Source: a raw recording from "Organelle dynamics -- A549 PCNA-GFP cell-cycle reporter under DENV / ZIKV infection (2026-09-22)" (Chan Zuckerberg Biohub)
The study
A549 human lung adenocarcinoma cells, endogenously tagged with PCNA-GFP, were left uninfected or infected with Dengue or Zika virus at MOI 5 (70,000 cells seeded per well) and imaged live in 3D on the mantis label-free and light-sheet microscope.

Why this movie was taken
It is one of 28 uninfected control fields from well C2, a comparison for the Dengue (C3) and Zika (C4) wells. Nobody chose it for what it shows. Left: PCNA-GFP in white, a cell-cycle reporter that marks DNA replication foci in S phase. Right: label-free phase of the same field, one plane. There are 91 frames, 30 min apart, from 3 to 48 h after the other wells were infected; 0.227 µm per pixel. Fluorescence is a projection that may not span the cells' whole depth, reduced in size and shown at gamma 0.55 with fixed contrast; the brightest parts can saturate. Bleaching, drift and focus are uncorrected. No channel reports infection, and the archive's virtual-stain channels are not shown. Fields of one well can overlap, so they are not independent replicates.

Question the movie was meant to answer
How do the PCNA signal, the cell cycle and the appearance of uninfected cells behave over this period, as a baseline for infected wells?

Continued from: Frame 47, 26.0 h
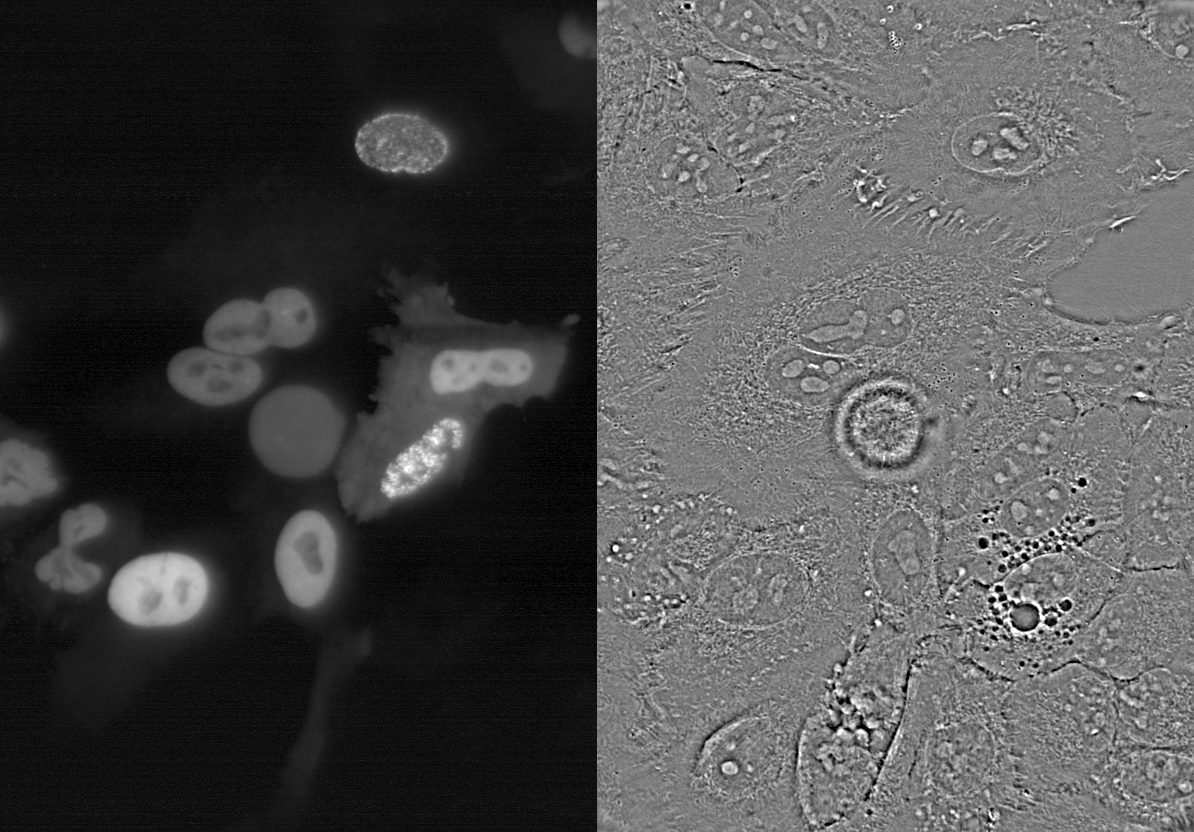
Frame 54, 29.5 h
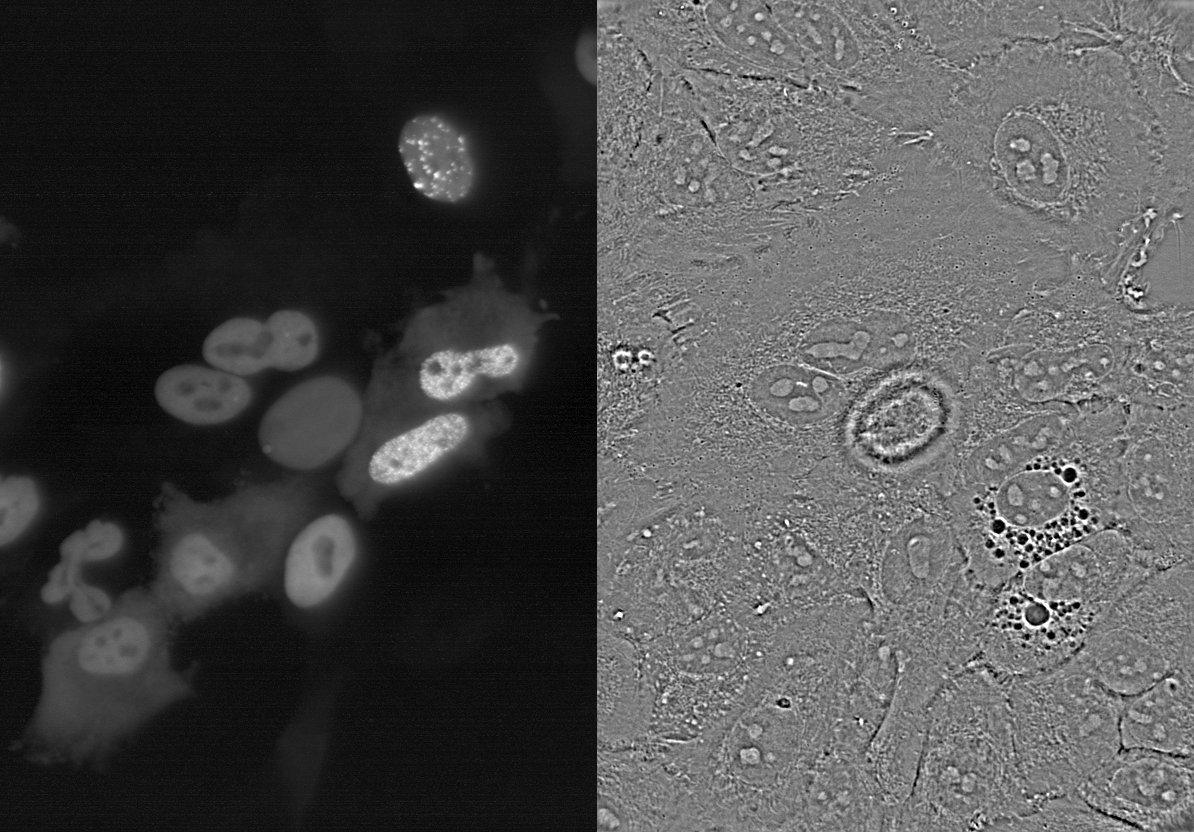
The lower-left cell divides promptly beside a neighbour that still cannot. Its nucleus turns mottled and loses nucleolar outlines at 26.5 h, fitting prophase condensation. By 27.0 h PCNA fills the round cell around two parallel dark bars, probably separating chromosome sets in early anaphase. By 28.0 h two daughters are spreading, and their nuclei slowly gain PCNA through 29.5 h, probably by re-import. The upper-central cell stays round, with diffuse PCNA and occasional small blebs, 8 h after entering mitosis. Shared illumination alone therefore does not explain its arrest.

The dumbbell nucleus enters S at 27.5 h, about 3 h after its sister, with foci in both lobes together, supporting one nucleoplasm. The sister's foci become finer and more widespread, favouring replication over damage.

The uppermost nucleus reaches late S: large clusters at 29.0 h become fewer by 29.5 h, 15.5 h after entry. The two daughters of the untagged division at the bottom are flat by 26.5-27.0 h, each with a nucleus, so that cell passed from visible condensation to daughters in about an hour.

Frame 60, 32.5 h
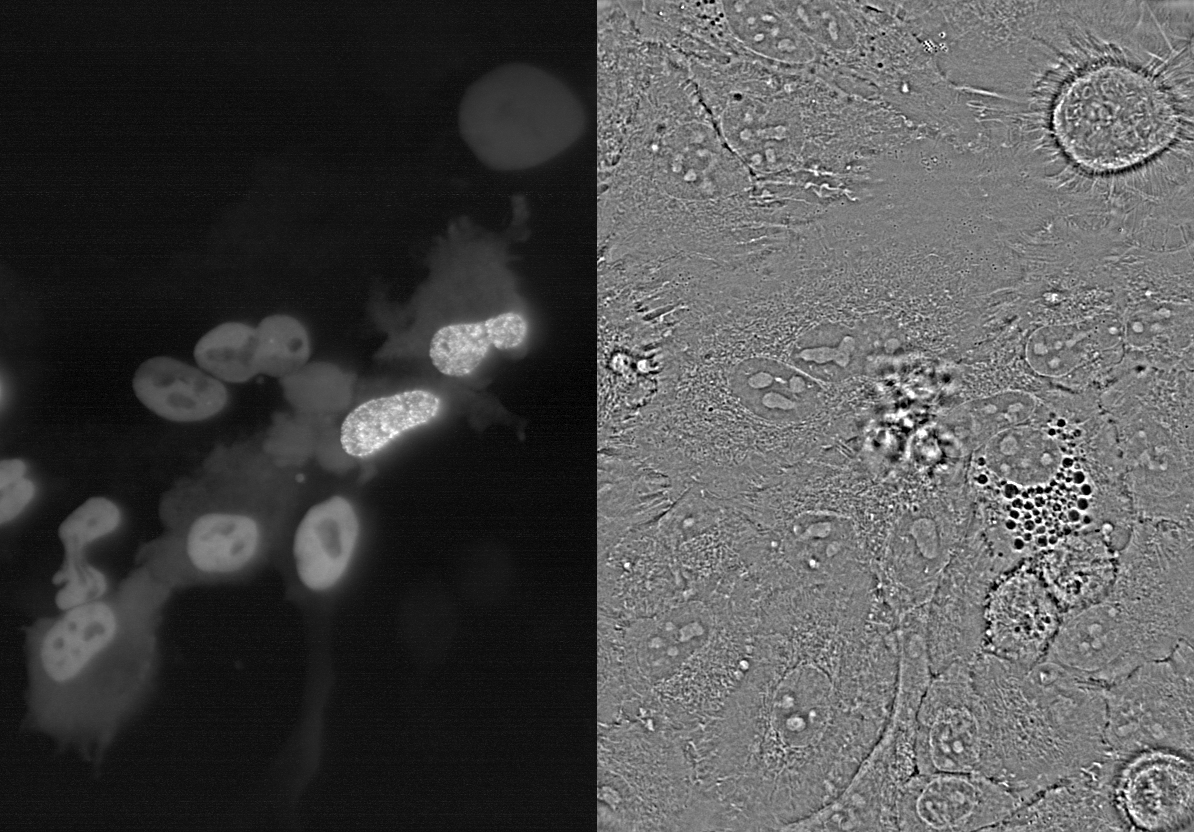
The arrested upper-central cell leaves its rounded mitotic state after about 10 h. It stays round through 31.5 h, distorts at 32.0 h and breaks into a mass of blebs by 32.5 h. Either death or late mitotic exit would fit: in drug-arrested cells, MCL-1 loss may time death while slow cyclin B1 loss permits exit without division (PMC4868679). PCNA still fills its lobes, so its surface shows no sign of having leaked, but no nucleus has re-formed.

Meanwhile the uppermost cell finishes S: its last clusters vanish between 29.5 and 30.0 h, about 16 h after entry. It spends roughly 2-3 h in G2, then rounds on dense retraction fibres by 32.5 h as PCNA spreads cell-wide. Its long S, like the lower-left cell's, has not prevented mitotic entry.

The lower droplet-bearing cell, born in the division at 5.0 h, rounds at 32.0 h and forms two daughters by 32.5 h, an untagged cycle of about 27.5 h. Each daughter has a faint signal matching weak tag expression or autofluorescence. An untagged cell at the bottom edge rounds at 31.0 h and is two by 31.5 h. The right-hand daughters keep replicating; the clustered nuclei stay smooth.

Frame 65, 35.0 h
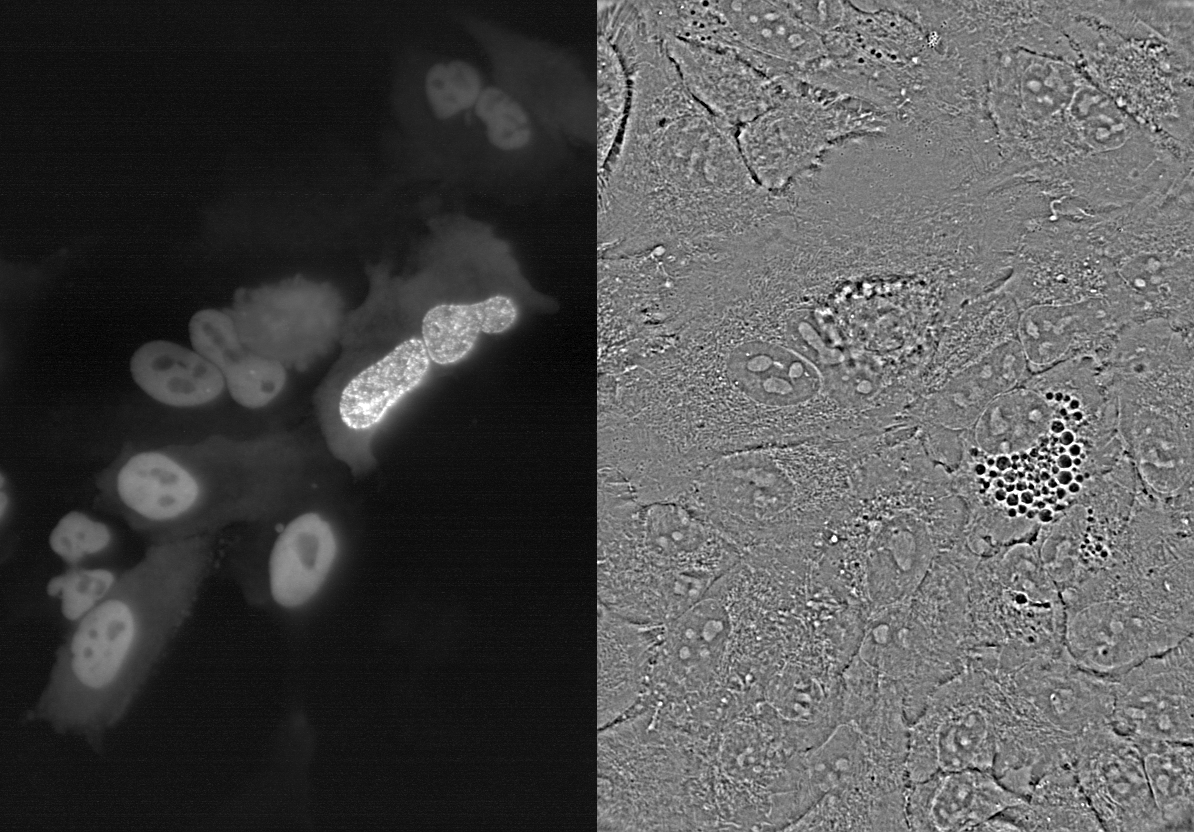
The arrested upper-central cell is probably leaving mitosis rather than dying. It keeps its PCNA, still blebs, and by 35.0 h spreads against and over the clustered nuclei, whereas a lysed cell should lose soluble PCNA. Mitotic slippage, as slow cyclin B loss erodes the arrest, would fit, but no clear PCNA-rich nucleus has re-formed and apoptosis is not excluded.

The uppermost cell splits promptly, bilobed and blebbing at 33.0 h. Two nuclei regain PCNA from 33.5 h, yet both lie within one cell outline. Phase shows a boundary between this cell and a PCNA-containing lobe with no visible nucleus, suggesting that cytokinesis left both chromosome sets on one side.

An untagged lower cell shows a chromosome-like rosette at 33.5 h and two daughters at 34.0 h, so mitosis can be quick here. The strand joining the left-edge nuclear lobes, possibly chromatin, thins to a faint thread by 33.5 h but is still detectable at 35.0 h.

The right-hand daughters still replicate, about 10.5 and 7.5 h into S. The lower-left daughters remain smooth, consistent with G1.

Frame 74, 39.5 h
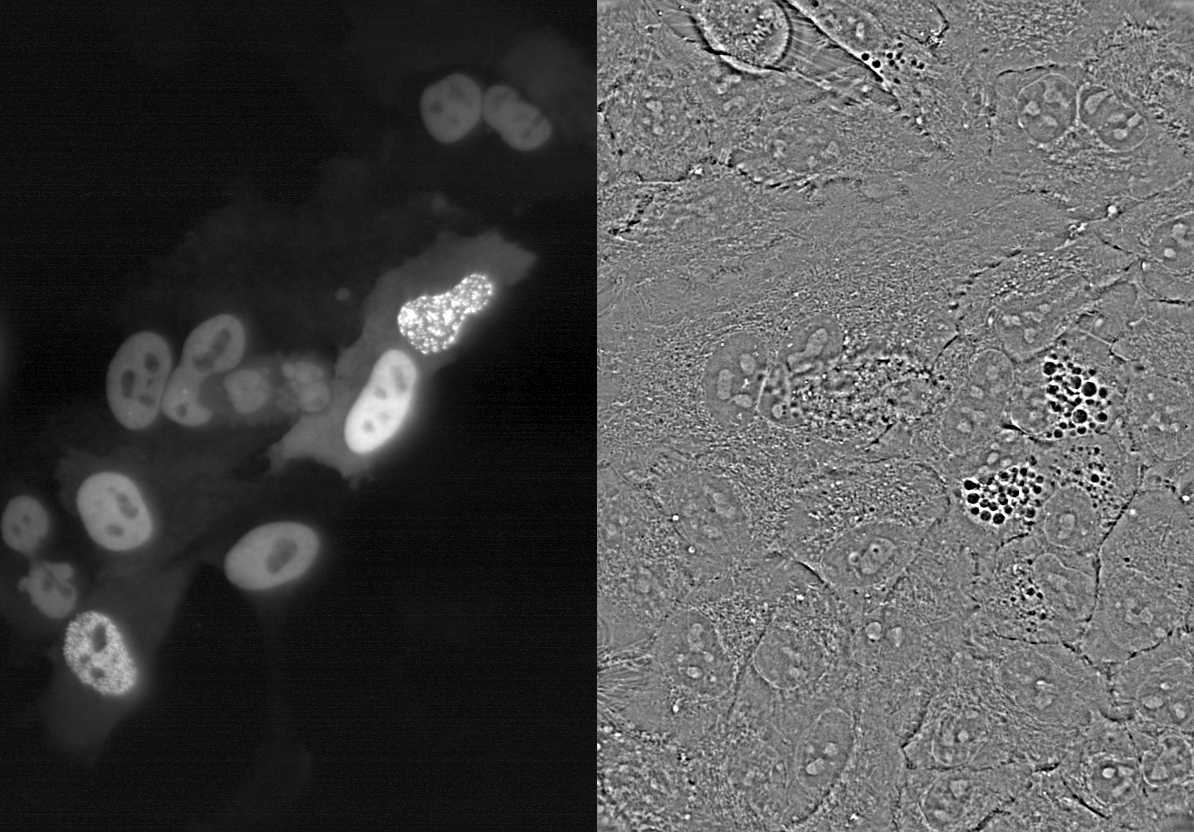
The arrested upper-central cell has left mitosis alive, strengthening the slippage reading. Several separate PCNA-rich bodies emerge from its diffuse signal between about 36.0 and 38.0 h and stay distinct at 39.5 h as the cell flattens. Envelopes have probably re-formed around scattered chromosome groups and begun importing PCNA, leaving one multinucleated or micronucleated cell without a visible division.

The first right-hand daughter to enter S finishes: large late-S clusters peak at 38.0 h, only a few foci remain at 39.0 h, and its nucleus is smooth and bright by 39.5 h, giving an S phase of about 14.5-15 h. Its dumbbell sister, about 12 h into S, has coarser clusters, fitting mid-to-late S.

One lower-left daughter enters S by 38.0 h, about 11 h after anaphase, while its probable sister stays smooth. Its foci again begin coarse and then become finer, weakening damage as an explanation for the earlier case.

The other droplet-bearing sister, also born at 5.0 h, rounds at 37.5 h and is two cells by 38.0 h, both inheriting droplets. Its cycle took about 33 h against 27.5 h for its sister, so uneven sister timing is not confined to tagged cells. A tagged cell at the left edge enters mitosis by 38.5 h, with PCNA throughout its cytoplasm.

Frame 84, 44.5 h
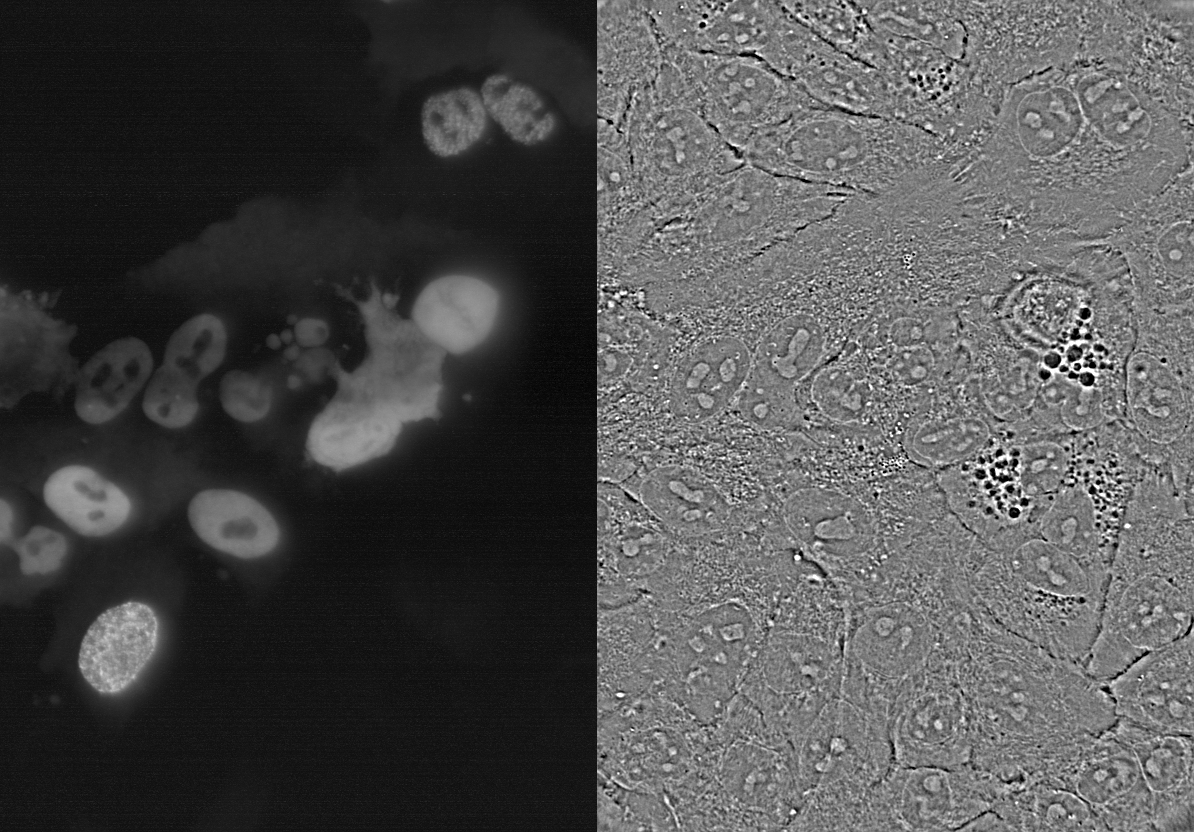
The right-hand lineage completes a full baseline cycle. The first daughter, still smooth in G2 at 41.0 h, is round with cell-wide PCNA at 41.5 h and two blebbing lobes by 42.0 h, so it divides about 26.5 h after its own birth: roughly 9 h of G1, 15 h of S and 2.5 h of G2 plus mitosis. The long S therefore fits a near-daily cycle with a short G2. Its progeny spread, and by 44.5 h one has a nucleus with nucleoli that is only slightly richer in PCNA than its cytoplasm, so re-import looks slow; the other nucleus is not resolved. The dumbbell sister sheds its late-S clusters between 41.0 and 42.0 h, then rounds by 44.5 h with diffuse PCNA and a faint dark bar, probably a metaphase plate; its lobed nucleus has not blocked mitotic entry.

The uppermost cell's two nuclei start S within half an hour of each other (41.0 and 41.5 h), about 8 h after division. This near-synchrony suits shared cytoplasm, though closely timed sisters remain possible.

The slipped cell survives with separate bodies lacking foci. The lower-left daughter's foci become denser, while its probable sister and the clustered nuclei stay smooth.

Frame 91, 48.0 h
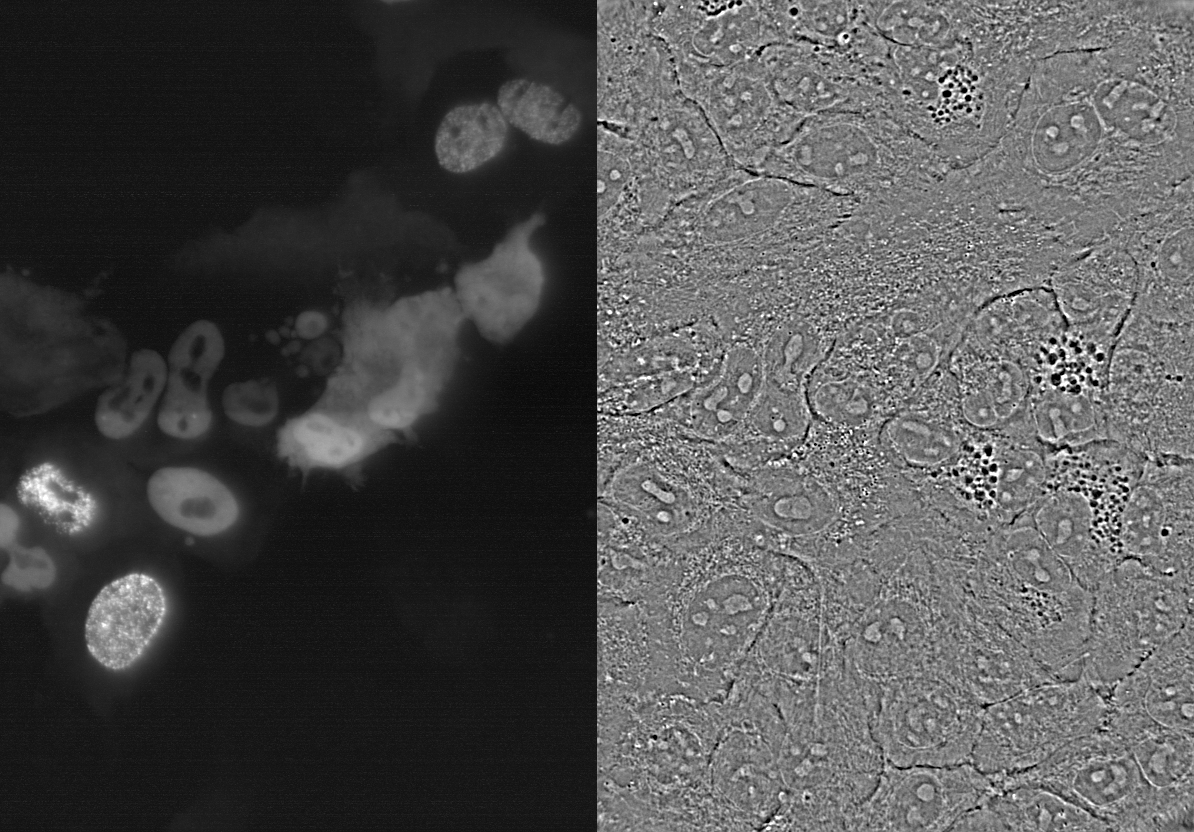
The dumbbell-nucleus cell satisfies its spindle checkpoint and divides: the metaphase figure at 44.5 h becomes two lobes by 45.0 h, blebs, and spreads by 46.0 h. Its cycle takes about 29.5 h (G1 12, S 14-14.5, G2 plus mitosis about 3), against 26.5 h for its sister, so G1 accounts for nearly all of the difference. Two nuclei now stand out within the lower, merged part of this lineage's spread cytoplasm, suggesting slow PCNA re-import.

The probable sister of the lower-left replicating daughter finally enters S. Its PCNA is smooth at 47.0 h and on intense, coarse foci at 47.5 h, about 9.5 h behind its sibling. Coarse first foci now recur across entries, but early damage loading remains possible.

The uppermost pair and first lower-left daughter keep replicating. The slipped cell survives without foci, perhaps through the p53-dependent G1 arrest that long mitosis causes elsewhere (PMC12316910). The clustered nuclei have shown no S phase in 45 h. Extra nuclei alone need not explain that: the uppermost cell has two nuclei and is replicating, and fibroblasts and epithelial lines can cycle after failed division (PMC554097). At the left edge, the thread between the nuclear lobes persists. Untagged cells still divide, one with a metaphase plate at 45.5 h, so this uninfected baseline remains proliferative but heterogeneous.

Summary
PCNA clamps load onto DNA at replication forks and are released when copying ends, so nuclear PCNA goes from smooth to speckled to large clusters and back to smooth. It then spreads cell-wide when the envelope breaks down at mitosis. The uninfected cells run this programme out of step. The lower-left cell enters S at 5.5 h, finishes by 24.0 h and divides at 27.0 h. The right-hand cell finishes S by 13.0 h and segregates its chromosomes at 15.5 h. One of its daughters divides again by 42.0 h and the other by 45.0 h, giving cycles of about 26.5 and 29.5 h. The upper-central cell instead stays in mitosis from about 21.5 h to 32 h, then returns to interphase with several nuclear bodies, probably by slippage. The uppermost cell divides at 33.0 h but keeps two nuclei in one outline, which start S at 41.0 and 41.5 h. Untagged cells divide throughout. A droplet-bearing one divides first, at 5.0 h, and its daughters divide at 32.5 and 38.0 h (cycles of about 27.5 and 33 h). The open substrate at 3.0 h is filled by about 30 h.

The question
The movie answers this partly. PCNA gives clear baseline timings: S lasts about 14-18.5 h, G2 about 1-3.5 h, and normal mitosis passes from envelope breakdown to segregation in about 1 h. G1 varies from about 8 to 20.5 h. Another control field of this well shows a similarly long S (about 16.5 h in the one nucleus followed from entry to exit), so long replication is not confined to these lineages. The best evidence is S entry at 5.0-5.5 h, S exit at 12.0-13.0 h, division at 14.5-16.5 h, and the complete cycle from 15.5 to 42.0 h. Cells stay mostly flat and healthy, with no confirmed death. However, only a few related lineages are tagged, and many cells lack visible PCNA, so divisions must be counted in phase as well. Uncorrected bleaching and focus prevent intensity comparisons. Long mitosis, multiple nuclei and lobed nuclei already occur without virus, so none of these alone indicates infection.

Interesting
1. The upper-central cell holds mitosis for about 10 h after a long S phase, then forms separate PCNA-rich bodies by 38.0 h. This probably reflects checkpoint arrest and slippage (moderately sure). Replication stress may contribute, but cells with equally long S under the same light divided promptly. Chromatin and cyclin B reporters, checkpoint (MPS1) inhibition and varied light dose would test it.

2. The clustered nuclei, two of which are probably lobes of one nucleus, never show replication foci. The lower central mononucleate cell also stays smooth throughout, while the uppermost cell enters S with two nuclei, so extra nuclei are neither necessary nor sufficient for not cycling. Long-lasting exit from the cycle is likely, although its cause is a guess. Staining for p21, p53 and Ki-67, plus EdU labelling and DNA content, would test it.

3. Sisters enter S about 3 h apart in the right-hand lineage, and probable sisters about 9.5 h apart at lower left; the untagged droplet-bearing sisters divide 5.5 h apart. Unequal inherited damage or p21 could lengthen one G1. The timing gap is fairly sure, but the mechanism is speculative. A CDK2 sensor with p21 and 53BP1 reporters across many sister pairs would test it.

